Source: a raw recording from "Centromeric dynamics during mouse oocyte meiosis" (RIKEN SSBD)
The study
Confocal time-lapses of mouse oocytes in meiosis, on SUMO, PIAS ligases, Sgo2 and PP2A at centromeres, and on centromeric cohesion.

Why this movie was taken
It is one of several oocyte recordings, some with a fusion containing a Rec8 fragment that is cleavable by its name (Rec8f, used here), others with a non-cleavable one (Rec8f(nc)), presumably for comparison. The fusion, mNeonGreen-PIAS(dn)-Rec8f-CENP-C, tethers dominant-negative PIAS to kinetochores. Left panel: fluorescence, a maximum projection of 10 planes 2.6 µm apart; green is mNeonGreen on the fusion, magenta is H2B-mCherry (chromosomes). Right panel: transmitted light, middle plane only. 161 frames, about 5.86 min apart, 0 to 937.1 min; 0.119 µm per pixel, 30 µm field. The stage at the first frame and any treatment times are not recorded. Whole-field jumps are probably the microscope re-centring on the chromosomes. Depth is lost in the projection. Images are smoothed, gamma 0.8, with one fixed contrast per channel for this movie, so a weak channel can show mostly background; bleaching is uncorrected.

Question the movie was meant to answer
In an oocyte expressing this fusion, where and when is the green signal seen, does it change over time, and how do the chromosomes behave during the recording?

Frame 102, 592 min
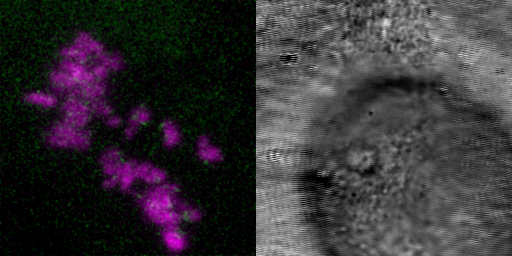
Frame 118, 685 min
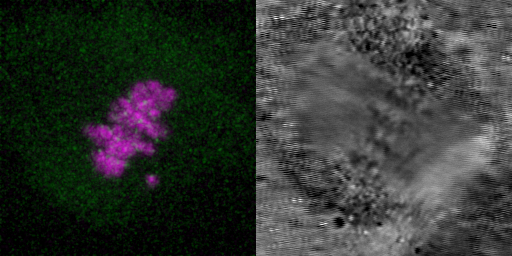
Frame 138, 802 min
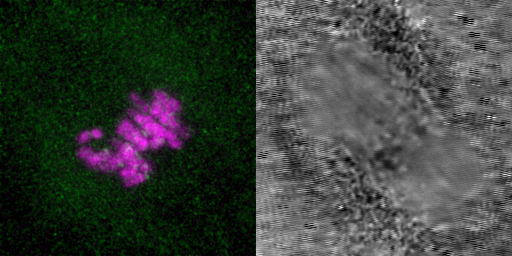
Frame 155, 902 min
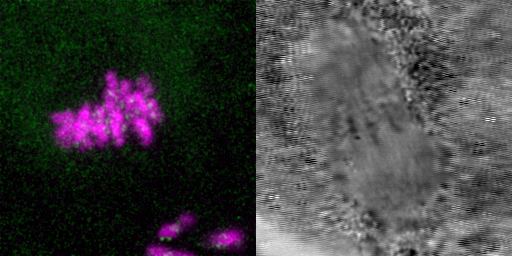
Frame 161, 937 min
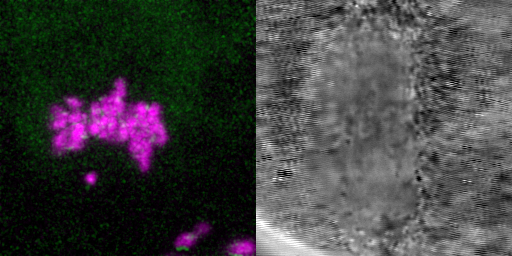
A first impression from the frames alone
Small chromosome bodies repeatedly lie off the plate, each with roughly half a dyad's chromatin or less. Frames: compact H2B-mCherry bodies stand off the plate from about 633 to 937 min, including two on opposite sides at 855 min. Earlier notes put each at about a quarter to a half of an average dyad. Established: sister chromatids normally stay joined at centromeres in metaphase II, and a lone chromatid cannot biorient. Inference: one dyad or more may have lost centromeric cohesion, which matters because the tethered dominant-negative PIAS could disturb Sgo2-PP2A protection. Small unaligned dyads remain possible, and strays also occur with the non-cleavable fusion, so Rec8f cleavage is not required.

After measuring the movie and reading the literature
Two half-sized chromosome pieces shuttle around the egg's plate
In one mouse egg, one or two small chromosome pieces, mostly smaller than half a normal two-stranded chromosome, keep leaving the lined-up chromosomes and turning up on either side of them for over five hours, probably because one chromosome came apart into its two strands too early.

What cannot be tested here comes first: kinetochores per body, an intact 19 on the plate, sister origin, and dependence on PIAS(dn), because green is too weak, the plate is edge-on, bodies are not tracked and no PIAS-free oocyte exists.

Seen, in one oocyte: after a disordered first division, one or two compact chromatin bodies lie off the metaphase II plate, in 35 of 50 frames from 112 to 161, and never more than two. With a consistently signed axis, the single detected stray changes side 8 times, three times between adjacent frames, and in frame 147 there is one body on each side. Two bodies trading places in and out of the plate could account for some changes.

Size is suggestive, not decisive. The strays have a median of 0.36 of plate/20, and 33 of 41 detections fall below 0.47, the expected smallest dyad; 8 of 41 do not. Bivalents earlier in the movie give a smallest/mean of 0.50-0.56. Against this, a lone body with central green at frames 81-86, probably an intact dyad, reads 42-56 units, as dim as the strays. Near-equal pairs (8 of 9 frames) and the two-body limit favour two sister chromatids of one dyad; I put this at about 60%. That a chromosome unable to biorient shuttles is established: univalents in metaphase II oocytes moved back and forth between poles.

Projection and processing: the maximum projection could not create discrete bodies that persist over successive frames, but it distorts the ratio. Plate overlap and late saturation lower the reference and so raise the ratio, while defocus between 2.6 µm planes lowers the signal of a stray. It also hides strays above or below the plate, so absences in 15 of 50 frames and side changes are not complete records. Smoothing and bleaching matter less, since ratios are within frames.

Other oocytes: strays below 0.47 occur in 0/48 (L43), 2/40 (L33), 8/44 (L51), 14/55 (nc L4) and 17/47 (nc L9) frames, mixed with larger strays. The pattern of at most two, mostly sub-dyad strays is therefore in 1 of 6 movies, and cause by PIAS(dn) is untested.

In print, the probable source (Ding et al. 2018) was unreadable; a later paper cites it for SUMO/PIAS maintaining cohesin after anaphase I. The nearest paper opened, PMC12618256, live-tracks single chromatids after REC8 loss. What remains new is only this one case. The observation is real; cohesion loss is the likelier reading but unproven.

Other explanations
(a) One or two small unaligned intact dyads, about 20%: raised by the dim probable dyad at 81-86. Against: in two-body frames both would have to be near the smallest class (0.47), whereas the next size is 0.69.
(b) Chromatids from different dyads, or pieces exchanged with the polar-body set in the disordered division (frames 84-105 the sets lie close; strays at 109-111 lie between them), about 14%. Near-equal size argues mildly against.
(c) Broken chromatin, about 4%: both-way travel and occasional green argue against.
(d) Imaging artefact of existence, about 2%; an artefact of the size estimate is more likely (see the projection note in the full report).
Cause rivals: maturation or light stress, or sporadic premature separation.

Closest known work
Nearest: PMC12618256 (opened, passages): REC8 degradation in mouse eggs yields up to four single chromatids, with live-tracked scattering. Same probable event; differs in perturbation.
PMC8629431 (opened, passages): univalents placed in metaphase II oocytes 'moved back and forth between spindle poles' while host dyads aligned. Same motion; there univalents, not sub-dyad bodies.
PMC12436617 (opened, passages): cites Ding 2018; itself finds single sister chromatids in metaphase II when separase escapes cyclin B1 inhibition. Different cause, spreads.
PMC5454377 (opened, passages): premature sister separation in aged mouse metaphase II.
PMC8013787 (opened, passages): background on deprotection.
Left as new: only that a probable pair does this in one oocyte with the cleavable PIAS(dn) tether.

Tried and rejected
Kinetochore counting by green on strays: too weak (25, 30). Dyad counting by watershed even in face-on L43: 12-22 objects instead of 20 (29), so a 19-plus-2 count in the edge-on main plate was not attempted. Isolated objects in frames 76-89 as dyad standard: variable, and one speaks against the brightness argument (29, 38). Stray rate in a check for L43 (12/48) was false, from face-on peripheral dyads; a check, with a 300-px size cap, gives 0/48. A construct comparison was dropped: 4 cleavable and 2 non-cleavable oocytes including main, different plate views.

